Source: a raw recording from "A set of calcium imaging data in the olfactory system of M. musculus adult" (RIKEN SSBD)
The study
The authors use two-photon GCaMP imaging in living adult mice to record sensory neuron cell bodies, their axon terminals in olfactory bulb glomeruli, and mitral/tufted (M/T) cell dendrites and cell bodies. They compare activity during nasal airflow (natural breathing, artificial sniffing or continuous flow) and during odors at several dilutions.

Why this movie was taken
It is one of a series of short scans of the dorsal bulb, showing ongoing activity of M/T dendrites in glomeruli of an anesthetized mouse. Indicator: GCaMP3 (brighter when calcium rises). No odor is listed; sniff times and the airflow condition are unknown. Both panels show the same 509 x 56 µm strip, 0.66 µm per pixel. Top, gray: lightly smoothed fluorescence at fixed contrast. Bottom: dF/F against the mean of the whole movie, blurred by 5 µm; black no change, red to yellow to white increases (+12, +32, +60% or more), blue to cyan decreases (-10, -20%). Because the baseline is the movie mean, colors are relative to that average, not to a resting state. 120 frames, 0.061 s apart, 0.0 to 7.3 s. No motion or bleaching correction; detector offset not subtracted.

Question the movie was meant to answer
Does calcium in M/T dendrites change over time when no odor is listed, and if so where and with what timing?

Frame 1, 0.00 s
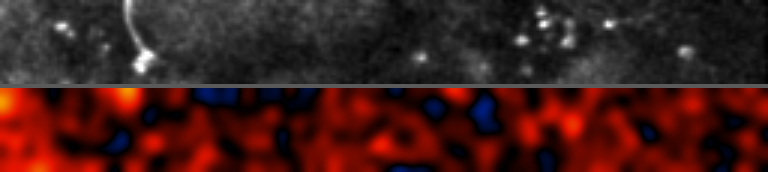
Mitral and tufted cells each send a primary dendrite into, usually, one glomerulus, where its tuft receives glutamate from the axons of sensory neurons that share one odorant receptor. Periglomerular and other local interneurons restrain that input. Depolarization and spikes that travel back into the tuft admit calcium, which brightens GCaMP3. Other work shows that many sensory neurons also respond to the mechanical force of airflow, so breathing alone can drive glomeruli rhythmically. With no odor listed, this scan asks whether the dendrites are active anyway. Sampling at about 16 Hz could follow breathing-paced signals, although GCaMP3 will smooth fast ones.

The broad, dim haze is probably dendritic neuropil, the fine branches of many tufts blurred together. A thin curved process ending in a bright swelling is probably a dendrite lying in the imaging plane, and the compact bright spots may be processes cut across. Their brightness alone could reflect indicator content rather than activity.

Calcium signal now sits modestly above the movie average over much of the strip, most clearly in the neuropil at the end nearest the curved process, with small patches below average between. The dendrites may be in an active phase, but one noisy frame cannot separate that from early fluorescence before bleaching.

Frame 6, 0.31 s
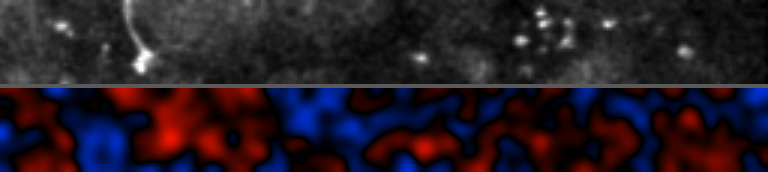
Calcium is falling in the M/T dendrites, as if an active phase that began before the recording were ending. The end neuropil is fullest at 0.06 s, about 20% above the movie average, and sinks steadily until it lies near the average at 0.31 s. A stretch starting about 90 µm past the curved dendrite falls with it, from about 14% above average to just below. The neuropil between them, beside the dendrite, stays raised by 5 to 10%. The end region and the farther stretch therefore probably belong to glomeruli whose input has just dropped, while the one between them follows its own course.

Probably sensory input slackened, spiking in the tufts dropped, and pumps and exchangers cleared the calcium; a waning breath could do this, but no sniff times are known. The regional difference argues against uniform bleaching as the whole explanation. Other scans in this series also begin several percent high and sink, so bleaching or settling at the start of the scan probably adds a weaker, widespread fall. The curved dendrite's upper part is the most strongly raised and also fades, but slight movement of so thin a process could mimic that.

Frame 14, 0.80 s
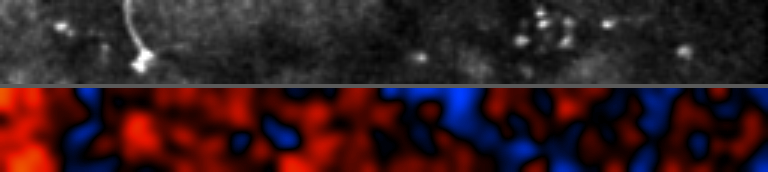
The M/T tufts in the end neuropil pass through two new active phases, at 0.49 and at 0.74 to 0.80 s. Calcium there climbs from near the movie average at 0.31 s to about 12% above it at 0.49 s, eases to about 4% by 0.61 to 0.68 s, then returns to about 16%. The stretch starting about 90 µm past the curved dendrite peaks at the same times but dips below average between them. With the high point near 0.1 s, that makes three peaks about a third of a second apart. Anesthetized rodents breathe 2 to 4 times a second, and air movement alone can drive sensory neurons (PMC7378796). So sensory axons are probably releasing glutamate onto these tufts with each sniff, although three peaks are few and no sniff record exists.

The falls between peaks take about 0.12 to 0.18 s. GCaMP3 calcium signals decay in about 0.22 s in beating heart cells (PMC4630588), so partial falls of this size can be calcium being cleared. The neuropil beside the dendrite recovers too, while the far end stays mixed, so drive is unequal between glomeruli. This return weakens bleaching as the explanation for the earlier fall.

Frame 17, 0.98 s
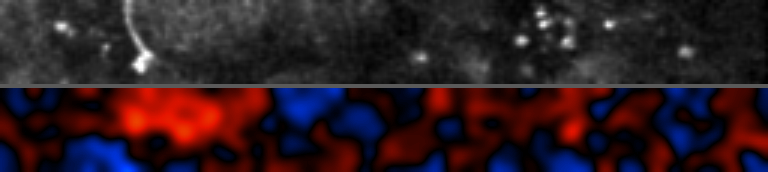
The M/T tufts beside the curved dendrite enter a stronger calcium phase just as their neighbours on both sides go quiet. The neuropil beside the dendrite is only slightly raised at 0.86 s, then rises together across about 90 µm to 12 or 13% above average at 0.92 and 0.98 s. The end neuropil sinks from about 10% at 0.86 s to the average by 0.98 s, and the stretch beyond the active territory drops from slightly raised to below average. The active territory's width suits one glomerulus, and the rounded haze there brightens slightly too.

The two outer falls look like the next trough of the cycle that peaked at 0.12, 0.49 and 0.80 s, since they happen together and last about as long as the earlier ones. The tufts beside the dendrite do not share that trough, so their glomerulus probably receives drive, or escapes local inhibition, on its own schedule. The sequence does not show activity spreading from one territory to another. Opposite changes in adjacent regions argue against bleaching and against a shift of focus across the whole strip.

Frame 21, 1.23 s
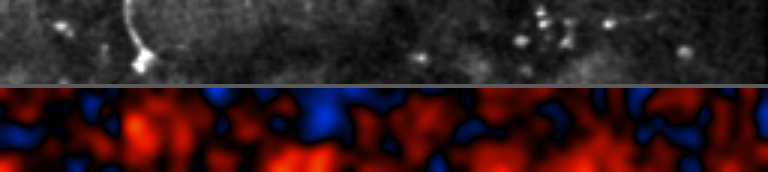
The M/T tufts beside the curved dendrite come out of their active phase while the neighbouring tufts pass through another beat. Beside the dendrite calcium is still about 14% above average at 1.04 s, with an abrupt border about 90 µm away, then falls to about 5% by 1.23 s, lasting longest near the dendrite. A decay over about 0.2 s after a plateau of three frames suits GCaMP3, and the stable territory strengthens the single-glomerulus reading; sensory drive has probably eased, or local inhibition has cut transmitter release.

Beyond that border the tufts are below average at 1.04 s and raised at 1.17 and 1.23 s, including the patch about 110 µm past the dendrite. The end neuropil rises with them, peaking at about 9% at 1.17 s and falling by 1.23 s. This is a fourth peak about a third of a second after the last, close to an anesthetized mouse's breathing rate. The haze beside the clustered processes also rises at 1.10 s and stays about 14% up through 1.23 s, so a further glomerulus may be joining in.

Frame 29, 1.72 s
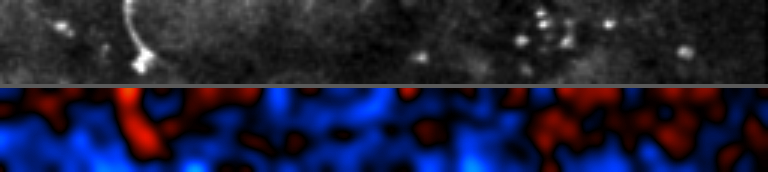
The curved M/T dendrite stays active after the tufts beside it fall quiet. The raised calcium that filled about 90 µm of neuropil has narrowed by 1.29 s mainly to the dendrite. From 1.41 to 1.72 s the signal stays about 15 to 25% above average along the shaft, while the neighbouring neuropil goes from mixed to below average. This one cell is probably still depolarized or clearing calcium slowly, while the others in the neuropil lose drive. A small focus shift could also brighten so thin a process, but sideways movement alone should give a paired rise and fall along its edges, which is not consistent here.

The end neuropil and the tufts beyond the 90 µm border rise again by about 7% at 1.47 s and then fall, about a third of a second after their 1.17 s peak. The haze beside the clustered processes rises with them, so breathing-paced input to several glomeruli becomes likelier. The fall at 1.66 s is broader than this cycle, lowering calcium signal in one frame even where no beat is seen, so bleaching, movement or shared noise probably contributes there.

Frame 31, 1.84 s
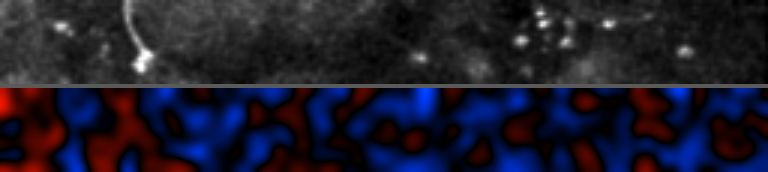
The curved M/T dendrite is losing the raised calcium that had outlasted its neighbours' activity. The signal is strong along the process at 1.72 s, persists mainly around the swelling at 1.78 s, and is only weakly above average by 1.84 s. Its drive has probably eased and calcium is being cleared, but most of the upper shaft's signal goes in a single frame, which is quick for GCaMP3. A small focus shift may therefore contribute, and may also have inflated the earlier brightness that I read as one cell staying active. The apparent retreat toward the swelling does not show calcium moving along the dendrite.

The end neuropil rises from below average to about 4% above it by 1.84 s, and the tufts starting about 90 µm past the dendrite recover from about 9% below average at 1.72 s to 3% below. Both are recovering together about a third of a second after their 1.47 s peak, so this is probably the same breathing-rate input again, riding on a lower overall level. The neuropil beside the dendrite, between them, shows no such beat.

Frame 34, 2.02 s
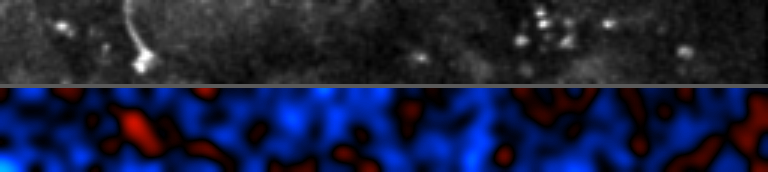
The M/T tufts settle into a quiet phase over most of the strip, while the curved dendrite's lower shaft stays above its own average. The lower shaft is raised by roughly 5 to 15% from 1.90 to 2.02 s, but the upper shaft drops below its average by 2.02 s. The cell may still be receiving input or clearing calcium slowly near the swelling. Opposite behaviour along one process also fits a slight tilt or focus change, to which a bright, thin dendrite is sensitive.

The end neuropil is slightly raised at 1.90 s and about 6% below average by 1.96 to 2.02 s. The tufts starting about 90 µm past the dendrite fall over the same frames, from near average to about 11% below. These two territories are again falling together after a weak peak near 1.87 s, so the quiet phase here is probably the trough between breathing-rate inputs. The neuropil beside the dendrite is low too, by about 5 to 8%, without having shown that peak, so weak overall drive, local inhibition or a shared decline must also be involved.

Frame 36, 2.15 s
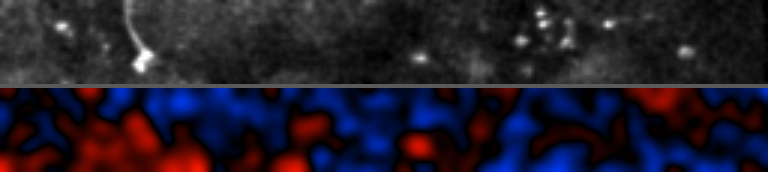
The M/T tufts in several territories start to leave their quiet phase, probably at the beginning of the next breathing-rate input. At 2.09 s calcium is lowest in the stretch starting about 90 µm past the dendrite, about 12% below average, and the end neuropil is low too. By 2.15 s both have recovered to near average. The neuropil along the margin nearest the swelling goes further, to about 12% above average across roughly 100 µm on both sides of the dendrite and continuous with the end neuropil. Renewed sensory glutamate release is the likely cause, since the last peak of these territories was about 0.3 s earlier. If the laser reaches that margin last in each frame, it would catch a rising signal first.

The raised patch passes below the dendrite rather than through the neuropil beside it, which stays low, so it can belong to the end neuropil's glomerulus or to one just outside the strip.

The dendrite's signal weakens at 2.09 s and recovers at 2.15 s, a brief dip that makes slight focus changes likelier and weakens my reading of sustained activity in one cell.

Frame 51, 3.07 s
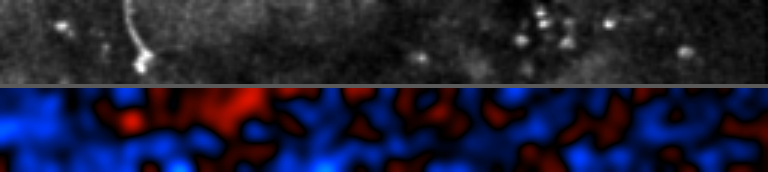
The M/T tufts of the end neuropil and of the stretch starting about 90 µm past the curved dendrite pass through three more beats, near 2.21, 2.52 and 2.89 s. Calcium in both rises to about 4 to 7% above average at each and falls below it between, with no lasting change. Peaks a third of a second apart, at two places separated by neuropil that hardly follows them, fit sensory input paced by breathing better than noise.

The lower shaft of the dendrite is on a slower course. It stays about 13 to 16% above average from 2.15 s, brightens to about 25% from 2.52 to 2.76 s, and is still modestly raised at 3.07 s. Calcium may have entered this stretch of one cell over several breaths and been cleared slowly. But the upper shaft is below average while the lower part is bright, so a slight tilt or focus shift of this process is at least as likely.

At 3.07 s the tufts beside the dendrite rise over part of their 90 µm territory while the end neuropil is in a trough, again out of step with it.

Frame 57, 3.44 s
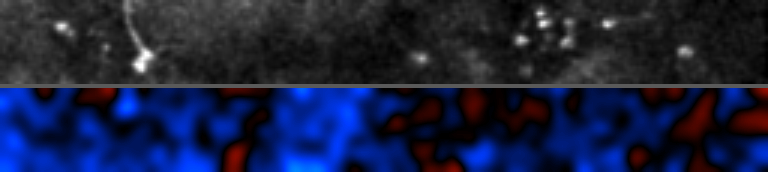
The M/T tufts of the end neuropil and of the stretch starting about 90 µm past the curved dendrite go through one full beat and into a deep trough. Both rise together at 3.19 s, stay slightly raised at 3.25 s, then fall to about 10 to 12% below average by 3.44 s. The rise comes about a third of a second after their last peak, so it probably marks the next breathing-rate input. A fall spread over about 0.2 s is within reach of calcium clearance reported by GCaMP3.

The neuropil beside the dendrite is already raised at 3.13 s, while the other two are still low, and has begun to fall by 3.25 s. So the broad increase at 3.19 s is an overlap of territories with different timing, not one common burst.

The trough is deepest just past the border about 90 µm from the dendrite, and the half with the clustered processes stays mixed. That border has now separated opposite changes several times at the same place, which supports a real limit between glomeruli. Low sensory drive between breaths, with or without local inhibition, would leave calcium low there.

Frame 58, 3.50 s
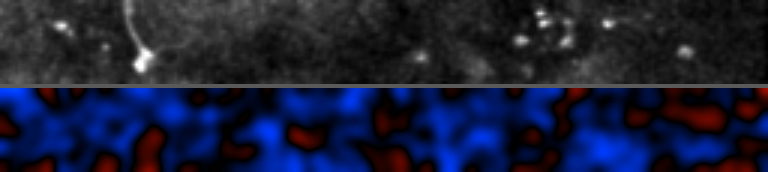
The M/T tufts are leaving the trough between two beats, although most neuropil is still below the movie average at 3.50 s. In the end neuropil calcium has recovered from about 10% to 5% below average, and in the stretch starting about 90 µm past the curved dendrite from about 12% to 7% below. The next peak would be due within about 0.1 s if these territories keep their pace, so renewed sensory glutamate release may be starting. One frame cannot separate that from noise.

The low in the stretch past the dendrite loses its uniformity, with one slightly raised patch about 20 µm wide; a patch this small and weak is no more than the flicker elsewhere. The neuropil beside the dendrite stays about 5% low and has not joined the recovery.

The curved dendrite is slightly raised around its swelling, too little to show renewed spiking. The half with the clustered processes remains mixed or low, so the recovery belongs to particular glomeruli and is not shared along the strip.

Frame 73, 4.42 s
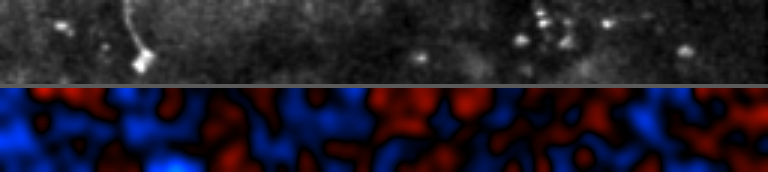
The M/T tufts starting about 90 µm past the curved dendrite keep beating, with calcium peaks near 3.62, 3.93 and 4.30 s. They reach about 10% above average at 3.93 s, from about 10% below at 3.74 to 3.80 s. The end neuropil peaks with them at 3.62 and 3.93 s but is weak near 4.3 s. Intervals of about a third of a second continue, so each rise is probably one sniff's worth of sensory glutamate release, and the falls between are mostly calcium clearance.

The tufts beside the dendrite rise at 3.80 s, across much the same 90 µm as at 0.98 s, while the beating stretch beyond the border is at its lowest. The broad increase at 3.93 s follows when the beating territories catch up. These tufts therefore probably belong to a glomerulus with other timing or weaker sniff coupling, and the recurring limit between the two stretches is probably a glomerular border.

The curved dendrite's shaft is now slightly below its average and shows none of these beats, so its earlier raised calcium has not returned.

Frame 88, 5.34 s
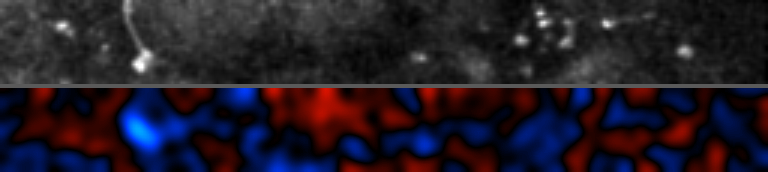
The M/T tufts starting about 90 µm past the curved dendrite pass through three more beats, near 4.67, 5.03 and 5.34 s. Calcium climbs from about 7% below average at 4.78 s to 10% above at 4.97 and 5.03 s, then slips below average by 5.15 s. A swing of this size over 0.2 to 0.3 s is compatible with GCaMP3, and it returns at the same place on time. Sensory input at breathing rate to one or two glomeruli is therefore the likeliest source. The end neuropil rises at 4.61 to 4.67 s and more weakly afterwards, while the neuropil beside the dendrite shows no such cycle.

The lower shaft of the dendrite meanwhile settles into a sustained low-calcium state. Signal just above its swelling is below average by 4.54 s, clearly lower at 4.72 s and about 15% low from 4.8 to 5.34 s. This cell has probably had little depolarization while calcium was cleared; since the same stretch was bright until about 3 s, the movie average makes a return to rest look like a decrease. The upper shaft is not low, so a lasting tilt or focus shift remains possible.

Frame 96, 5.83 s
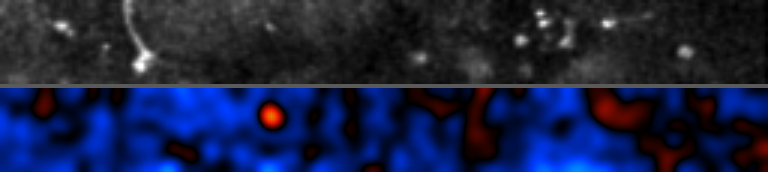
The M/T tufts beside the curved dendrite settle into a quiet phase, joining the low-calcium state already present in its lower shaft. Neuropil across roughly 80 to 90 µm past the shaft goes from about 4% to about 10% below average between 5.40 and 5.83 s. This overlaps the territory active near 1 s, so one glomerulus has probably lost sensory drive, although a slow focus change could contribute. The shaft no longer stands out clearly at 5.83 s, which weakens the case for a low specific to one cell.

The next stretch and the end neuropil make one more beat: both rise at 5.58 s, peak together at 5.64 s about 5% above average, and are 7 or 8% below by 5.83 s. The timing matches the earlier cycle, so breathing-rate input to them probably continues while their neighbour is quiet.

About 85 µm past the dendrite, a tiny spot brightens abruptly at 5.83 s. A fine dendritic branch may have admitted calcium, which should fade over several frames; vanishing at once would favour noise or something crossing the focal plane.

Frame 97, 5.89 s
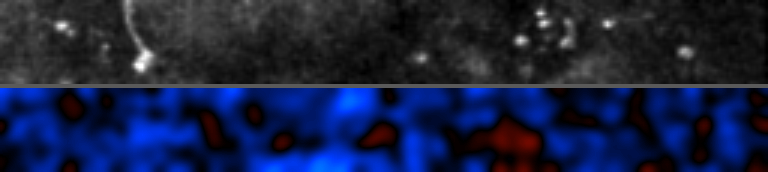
The M/T tufts are at a trough along most of the strip. The stretch starting about 90 µm past the curved dendrite is about 13% below average and the end neuropil about 7% below, a quarter of a second after their last peak, so both are probably between two sniff-paced inputs. The neuropil beside the dendrite is low as well, continuing its slower quiet phase, and the coincidence makes this one of the lowest moments of the recording so far. Bleaching adds little, because the average level has hardly drifted since about 2 s.

The tiny bright spot past the dendrite is gone after a single frame. GCaMP3 bound to calcium should have faded over several frames, so my suggestion at 5.83 s that a fine branch admitted calcium now looks unlikely; detector noise or something briefly crossing the focal plane fits better.

A weak rise about 50 µm wide appears beside the clustered processes, while the raised patch around the isolated process farther along disappears. So quick an exchange in places without a steady beat more likely reflects noise or a small focus shift.

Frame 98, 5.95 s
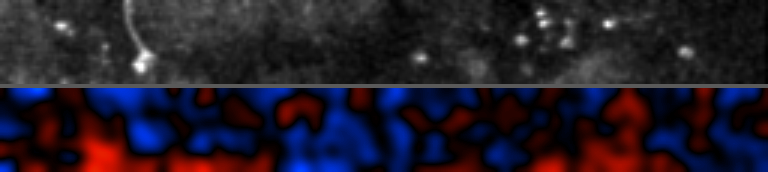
The M/T tufts begin their next rise, first along the margin nearest the curved dendrite's swelling. At 5.95 s calcium there jumps from about 9% below to about 16% above average, from about 40 µm on the end side of the swelling to about 85 µm past it, and the haze beside the clustered processes rises along the same margin. The end neuropil recovers to near average, and the stretch beyond the 90 µm border climbs from about 13% to 5% below. These territories last peaked about 0.3 s ago, so renewed breathing-rate release of sensory glutamate is the likely cause.

The rise favours one margin probably for two reasons: the neuropil there has beaten with the end neuropil before, and if the laser reaches that margin last in each frame, it catches a rising signal earliest. Movement or shared noise over one frame cannot be excluded. The dendrite's lower shaft and swelling remain below average beside the strongest rise, so this cell shows no sign of renewed spiking.

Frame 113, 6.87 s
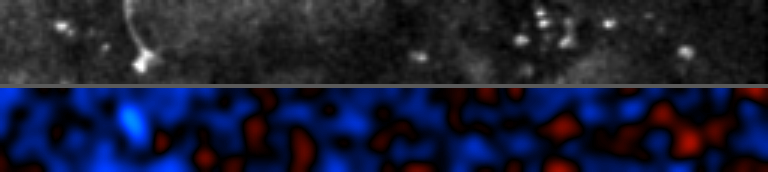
The M/T tufts starting about 90 µm past the curved dendrite beat three more times, with calcium peaks at 6.01, 6.32 and 6.69 s. Calcium there reaches about 6, 11 and 10% above average and falls below it between peaks, to about 9% below at 6.56 s. The end neuropil rises at the same moments but less strongly, and the tufts beside the dendrite keep a slower course, low at 6.2 s and slightly raised from 6.5 to 6.7 s. At 6.32 s the raised and low neuropil meet at the same border about 90 µm past the dendrite as before. A fixed place and a steady interval of about a third of a second make breathing-paced sensory input to one or two glomeruli the best reading; movement of the whole tissue should not stop at that border.

The curved dendrite keeps its low-calcium state. Its lower shaft is below average throughout, though less so from 5.95 to 6.4 s than around 5 s, and deepens at 6.87 s. This cell probably has little synaptic drive, but so sudden a final deepening could also reflect a small focus shift.

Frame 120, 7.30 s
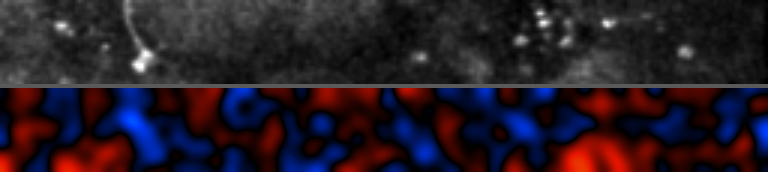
The M/T tufts in the end neuropil and past the 90 µm border make one last clear beat near 7.06 s, and calcium in both is rising again as the recording ends. The end neuropil is about 4% above average at 7.05 s, about 6% below at 7.11 to 7.18 s and about 3% above at 7.30 s; the stretch past the border follows it more weakly. Breathing-paced sensory input has probably continued to the end.

The rounded haze beside the clustered processes joins in: it is raised at 7.05 s, about average at 7.18 s, then about 17% above average at 7.24 and 7.30 s across about 50 µm that match the haze. This could be another glomerulus receiving glutamate, more weakly tied to the same pace. The last rise is larger than a usual beat, but the recording stops before its decay could confirm it, and a focus shift remains possible.

The curved dendrite's lower shaft stays about 10 to 15% low to the end, so the strong low at 6.87 s was not isolated. This cell has probably remained little driven since about 4.5 s, although lasting focus drift could contribute. It shows no beat, unlike the tufts on either side.

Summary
Mitral and tufted cells extend dendritic tufts into glomeruli, where sensory axons release glutamate and local interneurons restrain transmission. Depolarization admits calcium, which GCaMP3 reports; pumps and exchangers then clear it.

Tuft calcium rises and falls about 2.9 times a second in some territories for the whole recording. Two lead: the end neuropil, with the margin below the curved dendrite, and a stretch from about 90 to 250 µm past the dendrite. They peak together about 21 times, 0.35 s apart on average, from 0.12 s through 0.49, 0.80 and 1.17 s to 7.06 s, usually swinging some 10 to 15% from trough to peak. The rounded haze beside the clustered processes follows more weakly and is high at 7.24 to 7.30 s. The roughly 90 µm of neuropil between the two leaders barely follows; it has its own rise at 0.92 to 1.04 s and decays by 1.3 s. The dendrite changes more slowly: raised from about 0.7 s, brightest along its lower shaft at 2.5 to 2.8 s, and low from about 4.5 s to the end, less so near 6 s.

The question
The movie answers yes. M/T calcium varies without a listed odor, in particular territories and with regular timing. In anesthetized rodents breathing runs at 2 to 4 Hz, and air movement alone is thought to drive sensory neurons (PMC7378796), so breathing or artificial sniffs are the likely pacemaker. Three other scans of the series beat at 2.8 to 2.9 Hz too, each mainly in part of the strip. GCaMP3 signals decay in about 0.22 s in beating heart cells (PMC4630588), so it can follow this pace, with smoothing. Movement of the whole strip is a poor explanation: the beat stops within about 15 µm at a fixed border, the curved dendrite lacks it, and sideways shifts stay under about 0.4 µm. Depth motion is not excluded, and no sniff record proves the link. The average level falls about 10% in the first 1.7 s and then hardly drifts, so bleaching or settling matters mainly early.

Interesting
Neighbouring territories differ sharply in their beat (1.04, 3.80 and 6.32 s). Sensory neurons of different receptor types may differ in sensitivity to airflow, or inhibition may cancel the beat in one glomerulus. Confidence is high for the difference, moderate for breathing as its cause. Recording sniffs, stopping nasal airflow and mapping glomeruli with odors would test it.

The tufts beside the dendrite rise while the beating stretches fall (0.98 and 3.80 s). Their glomerulus may be driven at another phase, or respond to only some breaths. Confidence is moderate for 0.98 s, low for the later events. Longer recordings with sniff times and blocked GABA receptors could separate these.

The curved dendrite follows neither its neighbours nor the beat. It may be one cell with different excitability, or a process belonging to another glomerulus. Its upper and lower parts often change oppositely (2.5 and 5.3 s), which favours slight tilt or focus drift. Confidence is low. A calcium-insensitive red marker and a z-stack before and after recording would decide.

